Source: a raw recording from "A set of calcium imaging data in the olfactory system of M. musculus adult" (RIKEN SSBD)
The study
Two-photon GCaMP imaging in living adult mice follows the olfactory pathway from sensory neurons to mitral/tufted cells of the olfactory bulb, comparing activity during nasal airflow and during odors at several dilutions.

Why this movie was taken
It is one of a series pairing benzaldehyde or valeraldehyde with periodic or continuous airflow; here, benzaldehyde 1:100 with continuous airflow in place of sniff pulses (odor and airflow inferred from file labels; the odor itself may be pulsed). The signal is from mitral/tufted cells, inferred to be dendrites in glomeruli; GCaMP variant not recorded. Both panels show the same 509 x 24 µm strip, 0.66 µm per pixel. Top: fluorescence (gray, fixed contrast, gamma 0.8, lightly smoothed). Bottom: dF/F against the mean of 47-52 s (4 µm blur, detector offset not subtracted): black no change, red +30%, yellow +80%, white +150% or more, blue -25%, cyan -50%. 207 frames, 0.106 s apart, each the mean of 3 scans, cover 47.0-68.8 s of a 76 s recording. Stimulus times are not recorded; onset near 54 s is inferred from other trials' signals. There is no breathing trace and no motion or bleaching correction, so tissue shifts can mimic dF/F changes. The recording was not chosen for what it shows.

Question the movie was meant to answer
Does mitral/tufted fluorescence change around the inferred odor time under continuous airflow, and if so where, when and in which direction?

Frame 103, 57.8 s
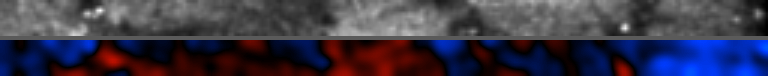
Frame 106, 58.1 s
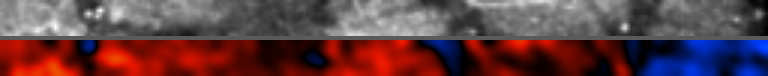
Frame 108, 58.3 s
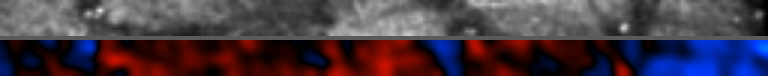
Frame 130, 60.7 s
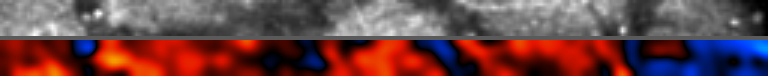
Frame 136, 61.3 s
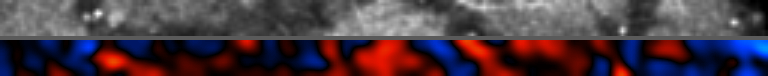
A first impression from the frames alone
The suppressed far-right glomerulus recovers while the others are still strongly active, not after they stop. Seen: the far-right stretch lies about 8-20% low through most of the bursting, then rises from about -17% at 60.3 s to baseline at 60.75 s and stays near it. At that moment the centre is near +29%, the right-of-centre stretch near +18% and the far-left near +15%. Inference: simple lateral inhibition driven by the active glomeruli should be at least as strong then, so the timing favours loss and return of tonic sensory or airflow drive, or an inhibitory source outside the strip. The notes use the recovery to argue against bleaching, but not to separate these mechanisms. Caution: drift brings a new bright patch and a compact spot into this stretch at about this time. Late odor excitation could also mask inhibition that persists.

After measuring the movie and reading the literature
A dimmed smell unit recovers around odor's end
In 1 of 3 mouse recordings with an almond-like odor, a dimmed patch of the smell center fully brightens while its neighbours are still in one last long burst, but that burst comes about when the odor pulses seem to end, so the timing does not reveal what had dimmed it.

The claim needs three things that cannot be run here: stimulus and airflow traces, an odor-free airflow switch, and input imaging or receptor block. Replication, which could be run, came out mostly against it: the far-right stretch fully recovers before its neighbours fall in 1 of 3 benzaldehyde trials.

Seen in that trial (136): while neighbouring stretches flash about every 0.6 s, the far right is dim. Relative to the late focal plane it goes from -27% at 60.2-60.5 s to +5% at 60.75-61.05 s, while left, centre and right-of-centre are +34, +48 and +29%. The rise occurs in all 12 sub-regions, is twice the largest odor-free change, and is not reproduced by scaling or slowly integrating neighbour activity. The tissue had already reached 95% of its final plane. Averaging three scans blurs timing by 0.1-0.2 s but would not create it.

In the sister trial (137), the far right reaches only about -10% during the last burst, a step within odor-free fluctuation, and returns to baseline at about 61.4 s, after the others have largely fallen. Under periodic airflow (138) it is still -28% at 61.05-61.4 s. Valeraldehyde causes no comparable suppression in 3 of 3 trials.

The neighbours' last burst is not ordinary. In 136 and 137 it follows a lengthened interval (0.74 s) and lasts 0.52-0.83 s rather than about 0.3 s. One stretch in 138 does the same at about the same time. It probably marks the end of the odor pulses (inference). The far-left stretch shows no such widening with valeraldehyde, which speaks against resumed airflow as a general cause.

Odor-free far-right fluorescence is higher in 4 of 4 continuous than in 2 of 2 periodic trials (0.33-0.39 against 0.29), so lost airflow drive may contribute to the dip. But focal planes differ, and benzaldehyde dims the stretch further under periodic airflow (0.286 to 0.177), so odor-specific suppression is also needed.

Thus timing does not favour one mechanism. Trials 137 and 138 fit lingering inhibition, 136 fits returning drive, and excitation can mask inhibition. Reduced excitatory input accompanying mitral/tufted suppression is already published (PMC8059884); inhalation-linked suppression is known as well (PMC6597857). What remains is a single well-measured recovery in one glomerulus. The source paper was not available.

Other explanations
(1) Odor-specific loss of the glomerulus's own input (receptor inhibition, adaptation): about 0.45 as a contributor. For: suppression in 3 of 3 benzaldehyde trials, no comparable one in 3 valeraldehyde trials. Against: nothing measured; input not imaged. (2) Lateral inhibition from visible stretches: about 0.35 as a contributor, not excluded. For: in 137 FR stays near -10% until the others fall, and in 138 recovers after L2 falls (half-fall 60.97 s). Against: positive zero-lag correlation with bursts; full recovery during the burst in 136; in 138 left, centre and right-of-centre are themselves suppressed, leaving only L2 as visible driver. (3) Inhibitor outside the 24 µm strip: cannot be tested. (4) Late odor or airflow excitation masking persistent inhibition: compatible with 136, cannot be tested. (5) Focus/drift making the recovery: about 0.05; plane stable across the rise. (6) Bleaching: does not explain a reversible dip. (7) Scattered or neuropil light: about 0.1 for the rise; it is flat across FR rather than graded from the neighbour, but may feed the burst-locked bumps. (8) Ordinary fluctuation: unlikely in 136, possible for 137's partial rise.

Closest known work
Nearest: PMC8059884 (opened, passages): glutamate and calcium imaging in mitral/tufted glomeruli; suppressive calcium responses are nearly always accompanied by reduced glutamate signal, with little evidence for lateral inhibition. Same: odor-specific suppression and reduced drive as explanation. Left as new: only the timing of one glomerulus's recovery against its neighbours' last burst, complete in 1 of 3 trials. PMC6597857 (opened, passages): artificial inhalation with odor- and air-linked suppression; uses single inhalations at 0.25 Hz, no continuous flow. Abstract openings only: PMC7335155 (odor antagonism in sensory neurons), PMC6367436 (sparse lateral inhibition), PMC3578271 (juxtaglomerular onset/offset coding).

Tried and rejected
Rejected as cause of the 136 rise: drift (late-plane fit and baseline), compact spot or new patch (12 sub-regions), burst-locked wobble and leaky integration of neighbours, saturation (at most 0.02% of pixels), duplicated frames (none). My earlier reading that resumed steady airflow produces the prolonged burst was weakened by a check. The regression is not meaningful in 138 (sniff modulation). Rigid registration restores only 0.75 correlation, so focus also changed. Processing: 3-scan averaging and smoothing limit timing to about 0.1-0.2 s and slightly blur edges, but cannot create a lasting 30% change; the dF/F reference does affect size, so an independent late baseline was used. The unsubtracted offset affects percentages, not order. The narrow strip and the 47-68.8 s excerpt hide outside sources and later drift.

